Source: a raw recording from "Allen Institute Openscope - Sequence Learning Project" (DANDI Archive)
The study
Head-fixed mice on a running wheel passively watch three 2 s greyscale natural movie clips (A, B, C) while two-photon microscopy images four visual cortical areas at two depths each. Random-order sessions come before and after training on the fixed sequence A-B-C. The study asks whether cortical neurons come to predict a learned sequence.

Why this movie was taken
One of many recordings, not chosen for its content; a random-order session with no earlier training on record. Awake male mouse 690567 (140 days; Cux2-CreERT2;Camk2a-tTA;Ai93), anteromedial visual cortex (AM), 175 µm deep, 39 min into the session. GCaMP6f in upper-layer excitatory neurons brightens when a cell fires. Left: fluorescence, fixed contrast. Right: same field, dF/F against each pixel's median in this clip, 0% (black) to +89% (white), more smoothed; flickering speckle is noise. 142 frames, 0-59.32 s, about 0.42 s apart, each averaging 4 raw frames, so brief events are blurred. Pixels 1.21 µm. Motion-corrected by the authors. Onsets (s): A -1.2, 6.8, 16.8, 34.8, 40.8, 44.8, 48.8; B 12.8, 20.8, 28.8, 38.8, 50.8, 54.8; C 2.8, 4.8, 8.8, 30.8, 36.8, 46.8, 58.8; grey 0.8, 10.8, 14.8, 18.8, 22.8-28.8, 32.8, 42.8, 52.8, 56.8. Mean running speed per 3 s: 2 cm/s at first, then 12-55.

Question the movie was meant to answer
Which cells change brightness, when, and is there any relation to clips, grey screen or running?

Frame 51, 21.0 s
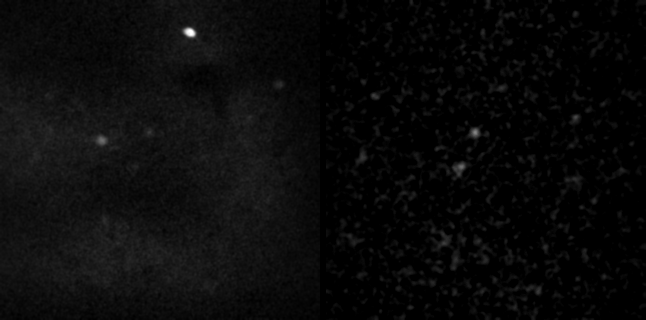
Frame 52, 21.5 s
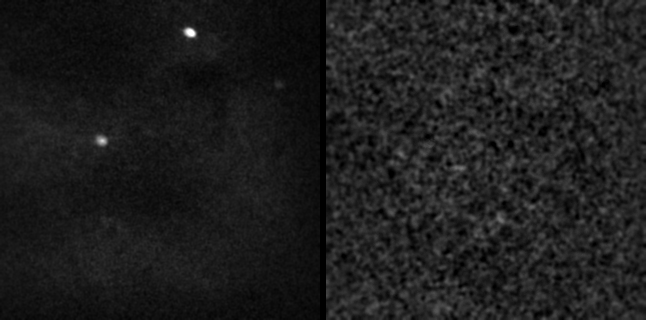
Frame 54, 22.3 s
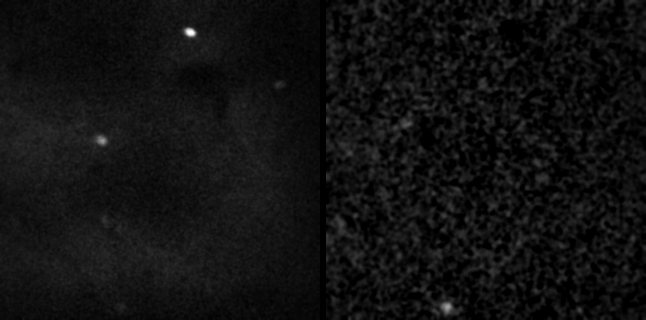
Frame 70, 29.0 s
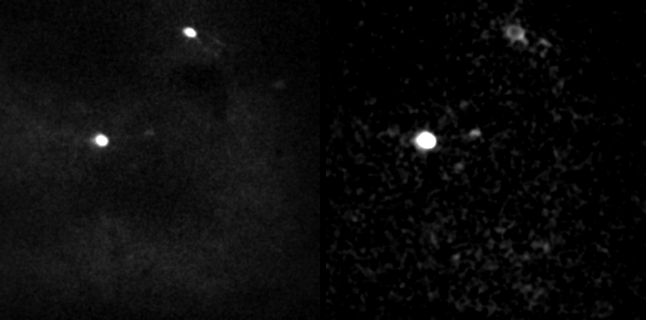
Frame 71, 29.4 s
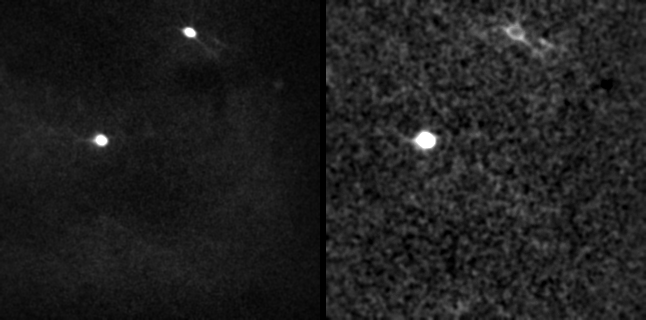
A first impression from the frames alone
One small neuron, described piecemeal in the notes, may be the best grey-screen cell. Seen: a compact spot at the same place is raised at 16.8 s (end of grey), 21.0 s (0.2 s after grey), 25.2, 26.9 and 28.6 s (long grey), 43.8 s (grey) and 59.3 s (0.5 s into C, after rising in grey by 57.6 s according to the notes). Note 18 also has small somata in this area fading after the grey at 52.8 s. The notes treat several of these as possibly separate cells. In the sheets it is not clearly raised in the middle or late part of any clip. Inference: it may fire in the absence of the clips, mostly a second or more after grey begins, unlike a simple offset response. It is active when the mid-left neuron is below its median, so it is not just a dendrite of that cell.

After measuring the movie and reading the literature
A small neuron that brightens mostly on grey screen
In one minute of recording from a mouse's higher visual area AM, one small neuron brightened in six of nine blank grey periods (three to six, depending on how strictly they are counted) and in none to two of twenty film clips, which fits the roughly one-in-ten grey-preferring cells already reported in mouse visual cortex.

What cannot be tested comes first: pupil, eye position, the full session and a second look at this cell in grey were not available. The claim is about one cell in one minute.

The first reader was right that scattered notes describe one cell. A small soma lies about 50 pixels right of the mid-left neuron, and its image is the same (r=0.98) whether that neighbour is bright or fading, so it is not a dendrite or halo.

At nominal frame times, 6 of 9 grey runs and 0 of 20 clip blocks contain a rise. All upward change falls in grey, which takes up 35% of the time; p=0.00015 with grey runs kept intact, and family-wise p=0.003 across 17 separate sources. Light in early clip frames is mostly a decaying tail. Ten of the 17 sources hardly rise in grey at all, so the analysis does not favour grey. A surround subtraction and empty control site rule out screen light, and motion is below half a pixel.

One check weakened this. Each frame averages about 0.4 s, and two small rises sit at the switch from grey to clip B. Dating events 0.2 s later puts both in clips: 5 of 9 grey runs and 2 of 20 clip blocks, p=0.005, or 3 of 9 and 2 of 20 with a stricter threshold, p=0.019. So 'only in grey' is not secure; 'mostly in grey' is. The three big bursts begin in grey under any dating.

The suggestion that it fires late in grey is only partly borne out. The largest peaks come 3-5 s into the long grey, which does not look like a simple offset response, but the two longest short-block latencies are the ambiguous events. None of two runs after clip C and six of seven after A or B responded (p=0.08), which is too few to say.

Five days later, with clips only, the probable same soma was nearly silent, with one weak event during clip B near the end of a running bout. Silence would also fit an inactive cell. In three other random-order fields no cell of this kind survived correction. In this field the top cell also leans to grey.

The best reading, inferred, is an upper-layer cell that prefers absence of contrast. Such cells are known: in mouse V1, 129 of 1368 layer 2/3 cells preferred grey, and some ramp late in grey before training. Suppressed-by-contrast cells are an older class. What remains new is area AM with random natural clips, for one cell. A real observation, and a new case of a known kind.

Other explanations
(1) Slow or clip-specific offset/rebound response: about 0.15. For: after A or B 6 of 7 grey runs respond, after C 0 of 2 (p=0.08). Against: peaks 3.3 and 5.4 s into the 6 s grey, scattered latencies. (2) Arousal, pupil or eye-movement events falling in grey: about 0.15. Against: running r=-0.06, similar running in grey and clips (34, 38 cm/s); but running is only 3 s means and pupil is unseen; the near-rest grey was silent and the day-145 event came near the running stop. (3) Sparse spontaneous bursts landing in grey by chance: about 0.1; pessimistic timing p=0.005-0.019 before selection among 17 ROIs. (4) Mixed cell: grey bursts plus weak B-onset responses at 20.8 and 54.8 s: about 0.04; 12.8 s, also B after grey, shows none. (5) Screen-light leak or dendrite of the mid-left cell: about 0.01 together; local subtraction, flat mirror site, r=0.98 template.

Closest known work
Nearest: PMC10849505 (opened): mouse V1 layer 2/3 two-photon; 129 of 1368 cells (9.4%) on day 0 and 10.3% on day 5 are selective for grey; one population fires about 300 ms after grey onset, a second ramps up to the end of the 800 ms grey, already before training. Same: superficial-layer grey selectivity, late-grey activity without training. Left as new: only area AM, natural clips and random 2 s blocks, in one cell. PMC7591255 (opened): suppressed-by-contrast cells long known at 1-5%, mainly VIP and rare in other Cre lines; Cux2 layer 2/3 population responds more at low contrast; V1, gratings. PMC11787536 (opened): VIP cells ramp without an image and are inhibited by the next; excitatory cells overall do not respond to omissions. PMC8967903 (opened): running effects across areas; inter-stimulus blanks discarded. PMC5030095 (opened): locomotion effects in grey at population level. PMC6948932 (de Vries 2020) could not be opened.

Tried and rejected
Light leak, residual motion, dendrite of the mid-left cell and coarse running do not explain the trace. Averaging 4 raw frames cannot create the three large grey bursts, which span several frames, but it can move the two small events at 20.6 and 54.7 s across the clip boundary. Baseline per-pixel median and display gamma do not depend on stimulus; I inverted the gamma and the two panels agree, r=0.99. The one-minute excerpt was not chosen for content but limits event numbers. A general grey bias is excluded as the cause: 10 of 17 ROIs have almost no rise in grey. Two fragments of the top cell, whose soma is saturated, also lean to grey (family-wise p about 0.02), so this cell is not unique in the field; the right cell does not pass correction (0.18). 'Consistently late in grey' is not established, and neither is dependence on the preceding clip.

